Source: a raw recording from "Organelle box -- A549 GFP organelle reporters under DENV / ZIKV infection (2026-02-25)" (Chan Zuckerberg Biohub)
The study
Live A549 human lung adenocarcinoma cells, with one GFP-tagged organelle marker per well, were imaged in 3D every 6 hours on a spinning-disk confocal in two uninfected wells, a Dengue-infected well and a Zika-infected well.

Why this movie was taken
It is one of many fields in a systematic collection comparing organelle markers across conditions, not chosen for what it shows. This field is from Zika well D2 (9 fields with this marker; fields may overlap and are not independent replicates). Left: GFP-tagged MAP1LC3B, a marker for autophagosomes, as a maximum projection that may miss part of the cells' depth, with gamma 0.7 and fixed contrast; the brightest parts can saturate. Right: label-free phase of the same field, one plane. There are only 4 frames, at 0, 6, 12 and 18 h after the first; filming began a few hours after virus addition, dose not given. Scale 0.352 µm per pixel. No channel reports which cells are infected. Bleaching, drift and focus are uncorrected, and cells can move, divide or detach unseen between frames.

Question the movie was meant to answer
Do the level and distribution of GFP-MAP1LC3B, and the cells' shape, number and arrangement, change or stay the same over 18 h in a Zika-exposed well, and how does this compare with uninfected and Dengue wells?

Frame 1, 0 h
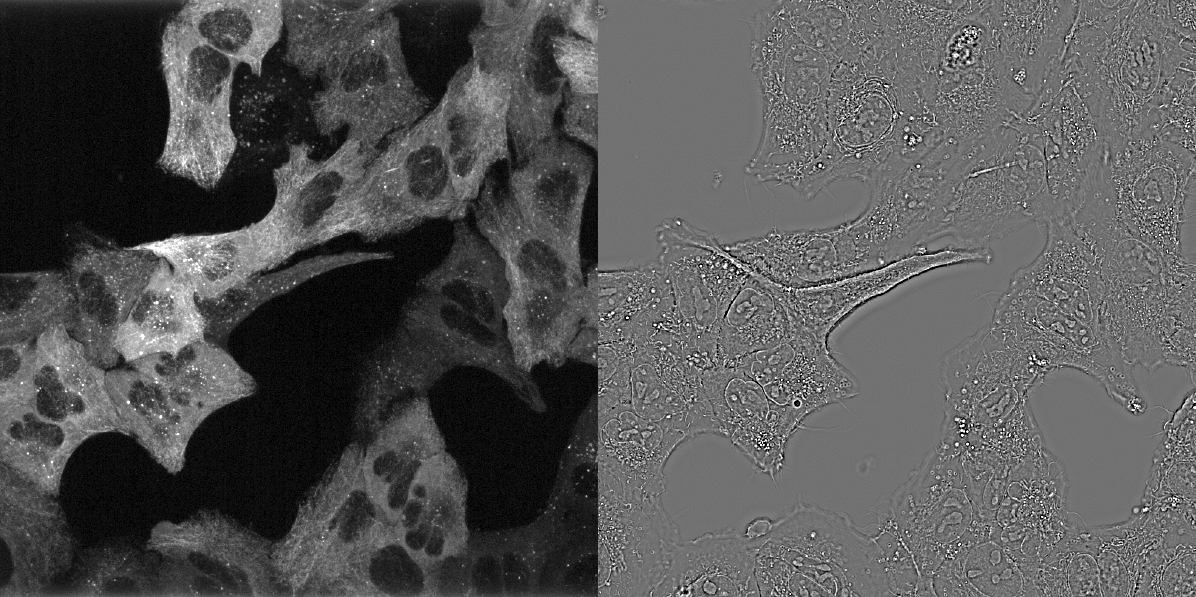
These A549 cells are running autophagy at a low to moderate level, with most of their GFP-LC3B still in the cytosolic pool. LC3B normally waits there as LC3-I. When a membrane forms to engulf cargo, the ATG5-ATG12-ATG16L1 machinery attaches LC3B to phosphatidylethanolamine, concentrating it into puncta; fusion with lysosomes then degrades the cargo and quenches GFP. Puncta therefore report a balance between formation and clearance, not flux.

Here, diffuse LC3B fills the cytoplasm and is sparser in the nuclei, while small puncta dot many cells, some clustered over or beside the nucleus. Its fibrous texture probably reflects LC3's known microtubule binding. Cells differ widely in reporter level, and one near the top has almost no cytosolic signal but dim puncta, which could be LC3B or autofluorescent lysosomes. Several cells have lobed or multiple nuclei, not evidence of infection by themselves.

In other work, Zika replicates on remodelled ER and can alter autophagy through its non-structural proteins. The experiment asks whether exposure shifts LC3B or damages the cells. Phase shows spread, adherent islands with tapered protrusions and no widespread rounding. Since virus was added hours earlier and infected cells are unmarked, this is an early reference, not an uninfected baseline.

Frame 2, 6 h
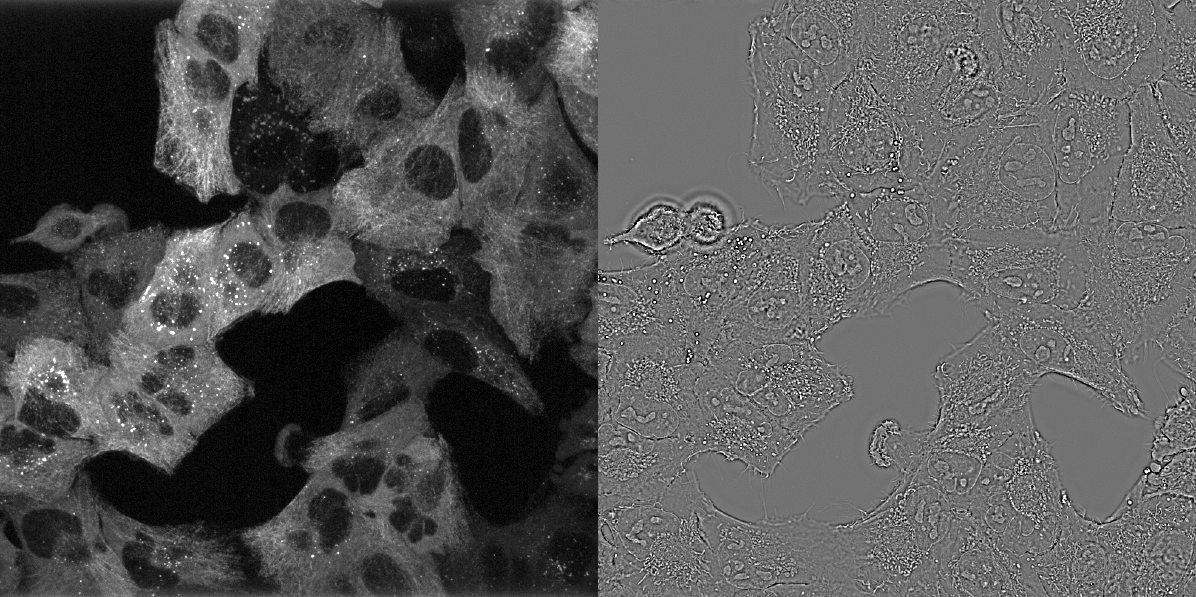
Several cells now hold more LC3B on membranes: in the left-hand island, distinct puncta rise about threefold and are larger and brighter, gathered around nuclei and in one tight juxtanuclear cluster. This is where dynein usually carries autophagosomes to meet lysosomes, so they are probably accumulating there through faster formation, slower clearance or both. LC3 recruited to single-membrane endolysosomes, or reporter aggregates, could look similar. The cytosolic pool remains, so only part of the LC3B has shifted. Many neighbours stay mostly diffuse and fibrous.

Uneven infection could produce this patchiness, but so could differences in reporter level, nutrients or cell state; an uninfected field of this experiment also gains puncta over these 6 h. In neural stem cells, Zika NS4A and NS4B induce autophagy by inhibiting Akt-mTOR, though other cells showed the opposite (PMC8538649); nothing here assigns the change to virus.

The sheet stays adherent and spreads from about 70% to 76% of the field, thickening the bridge that already joined the islands. One cell pushes a thin sheet into the central gap, ending in a thick, ruffled crescent with little LC3B, probably a lamellipodium, as migrating cells make. Two rounded, refractile cells at the left island's edge could be dividing, newly arrived or detaching; neither shows widespread cytopathic damage.

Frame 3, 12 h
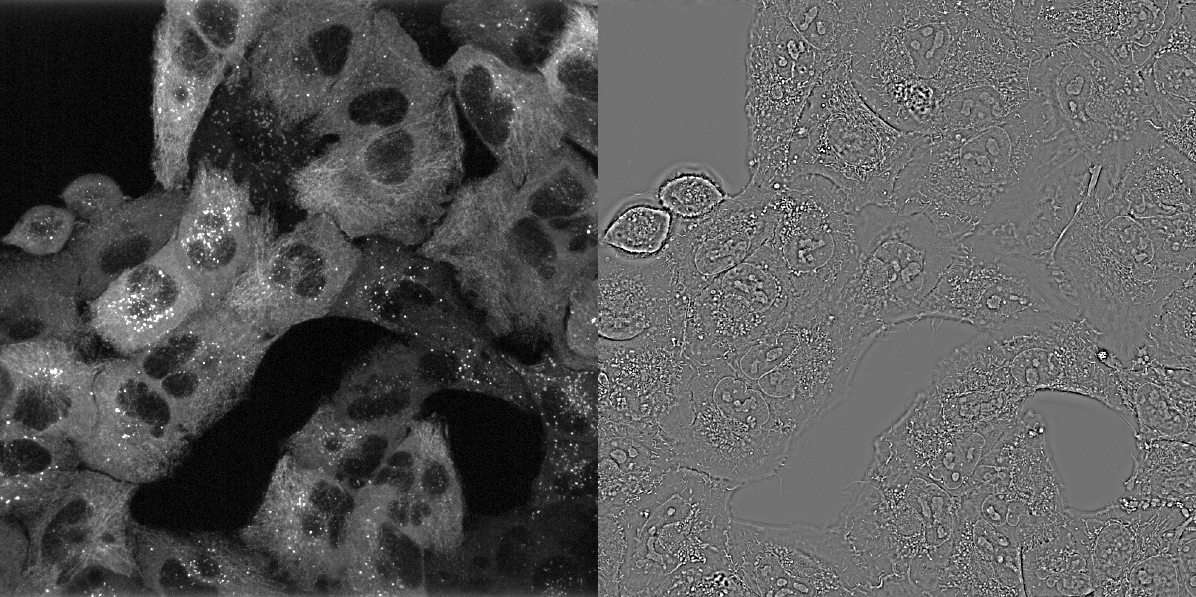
More cells now hold LC3B on membranes, and the change has spread beyond the left island. There, two cells gather denser perinuclear collections, though the island's overall puncta density does not rise further. The weakly expressing cells between the gaps, those at the field's edge beyond them, and the multinucleate group below gain many bright puncta, together about threefold since 6 h; some at the edge may be cells that moved in. Other neighbours remain diffuse and fibrous.

In the two densest cells, puncta cluster around a juxtanuclear zone low in cytosolic LC3B, beside an indented nucleus in the upper one. Smaller versions were already present at 6 h. Phase shows the zones finely granular and without clear nucleoli, favouring packed membranes, such as Golgi or endolysosomes at the centrosome, over a nuclear lobe. In other human cells, Zika gathers ER into a ring-shaped replication compartment around the centrosome, beside the nucleus (PMC13517270), so infection is plausible but unproven. Formation and blocked clearance remain indistinguishable.

The near-negative cell keeps its dim puncta, consistent with a stable low expresser or lysosomal autofluorescence.

The cells have migrated and narrowed the central gap without evident mass loss. The two rounded cells are still attached, making an ordinary mitosis lasting the whole interval unlikely. The ruffled extension in the gap is gone, so that protrusion has withdrawn or flattened.

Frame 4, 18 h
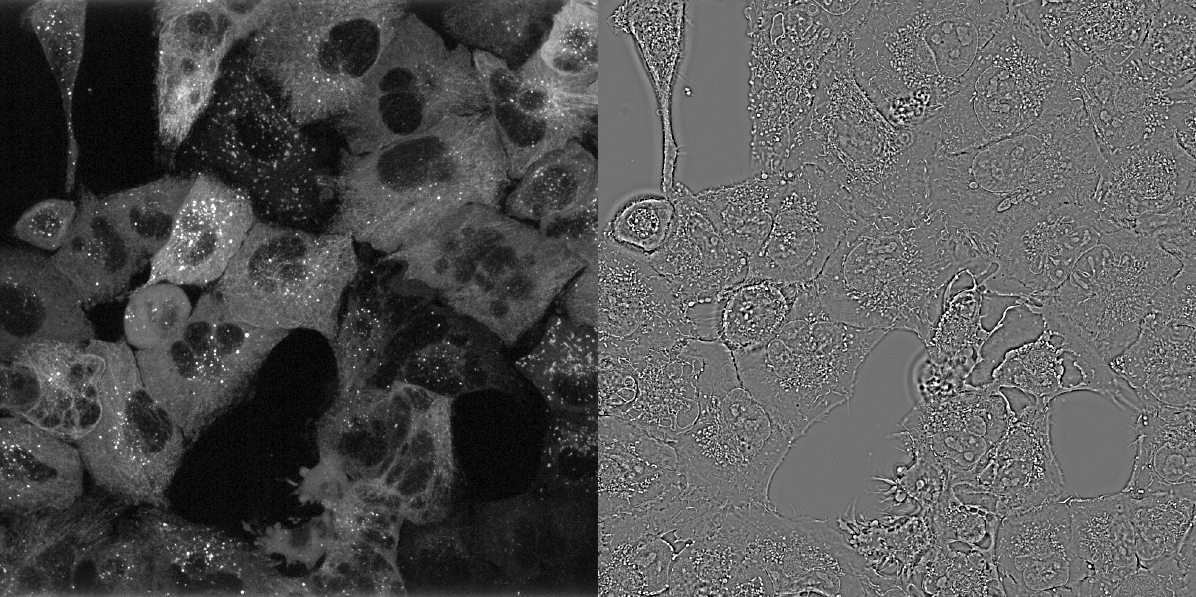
Several cells beside the central gap are now failing: their granular bodies have drawn in around the nucleus, large clear compartments have opened beside them, and two below carry blebs and spikes with mostly diffuse LC3B, while most of the monolayer stays spread. This is the first clear damage here, and it arose within one 6 h interval. The clear areas, the longest about 35 µm, resemble holes but still carry LC3B signal about two to several times that of bare gaps. Thin cytoplasm therefore probably spans them, making them more likely giant vacuoles than openings in the sheet, though a thin lamella left by a retracting cell could look similar.

In one left-island cell, LC3-bearing cytoplasm is squeezed into rims and strands around LC3-poor compartments; several are smooth, sharply walled and lack nucleoli, favouring vacuoles. Other LC3-poor areas nearby contain nucleoli and are nuclei or nuclear lobes. In other cells, Zika causes ER-derived vacuolation and paraptosis-like death (PMC6971992), so infection is a reasonable guess, but apoptosis or local stress could contribute.

The vacuolated cells beside the gap were weak expressers already punctate at 12 h, but strongly punctate neighbours at the field's edge and the upper punctate cell survive without such damage, so puncta alone do not forecast death. Where the upper cell's lower partner sat is a rounded cell with mostly diffuse LC3 and few puncta; if the same cell, it may be entering mitosis or dying.

The near-negative cell's brightest puncta are brighter, and it shows more of them over a larger area, at unchanged density. One of the two edge cells is still rounded; a spindle-shaped cell now trails a process to the other's place and is probably that cell, respread and migrating.

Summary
These A549 cells keep GFP-LC3B in a cytosolic pool and transfer part of it onto membranes, where it appears as puncta. Puncta number reflects both autophagosome formation and lysosomal clearance, so it does not measure flux. At 0 h most LC3B was diffuse or fibrous, with small puncta in many cells. By 6 h several left-island cells had more and larger puncta around their nuclei. By 12 h two of them held dense perinuclear collections around a juxtanuclear zone poor in LC3B, and weakly expressing cells around the gaps and at the field's edge had become strongly punctate, while other neighbours stayed diffuse. Until then the cells migrated and narrowed the gaps without widespread damage. By 18 h cells beside the central gap had drawn in and blebbed, with large clear compartments, probably vacuoles, beside their bodies; a left-island cell held LC3B-bearing rims and strands around LC3-poor compartments. Most of the sheet remained spread. Zika-driven ER remodelling and vacuolation could explain this sequence, but stress, nutrient depletion or reporter aggregation could contribute, and no cell's infection is known.

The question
LC3B distribution changed: distinct round puncta rose from about 4 to 10 per 1000 µm² of cell area over 18 h, unevenly between cells. Mean LC3B signal per cell area fell by about a quarter, but bleaching, spreading, saturation and projection prevent calling this a loss of protein. Cell cover rose from about 70% to 85% of the field; damage stayed local, appearing at 18 h. Net cell number is uncertain because cells cross the field edges and may divide or detach unseen.

In a limited comparison, a second Zika field rose from about 6 to 9 and a Dengue field from about 5 to 15, while three uninfected fields from two wells ended at about 6 to 8 (from 3, 8 and 6). Mean signal also fell, by about 6 to 15%, in these five fields. Large clear vacuoles appeared at 18 h in the second Zika field and the Dengue field but were not seen in the uninfected fields. Modest puncta gain and late vacuolation therefore go with virus exposure and are not specific to Zika. With one Dengue field, one Zika well and no infection marker, this is an association, and the early puncta rise also occurs without virus.

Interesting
1. Clear compartments up to about 35 µm long stand out at 18 h. They still carry LC3B signal above bare gaps, so they are probably vacuoles spanned by thin cytoplasm. ER-derived vacuoles, as Zika causes in other cells (PMC6971992), are a reasonable guess; residual lamellae are an alternative. I am moderately confident they are vacuoles, since similar walled ones fill cells in the second Zika and Dengue fields. ER, membrane and viral envelope staining would test this.

2. A cell with almost no cytosolic LC3B carried dim puncta whose brightest members became brighter by 18 h; their number rose as more of the cell came into view, at unchanged density since 6 h. It may be accumulating LC3B in undegraded compartments, or autofluorescent lysosomes. Reporter-free controls, LAMP1 staining and a tandem mCherry-GFP-LC3B reporter with bafilomycin would test this.

3. Damage clustered beside the gap, among weak expressers that were punctate at 12 h, while more strongly punctate cells elsewhere survived. LC3B accumulation may therefore be separate from death, an early step towards it, or even protective; with so few cells, confidence is low. Faster tracking with viral-antigen and caspase reporters, with and without ATG5 or ATG16L1, could test both local spread and protection.

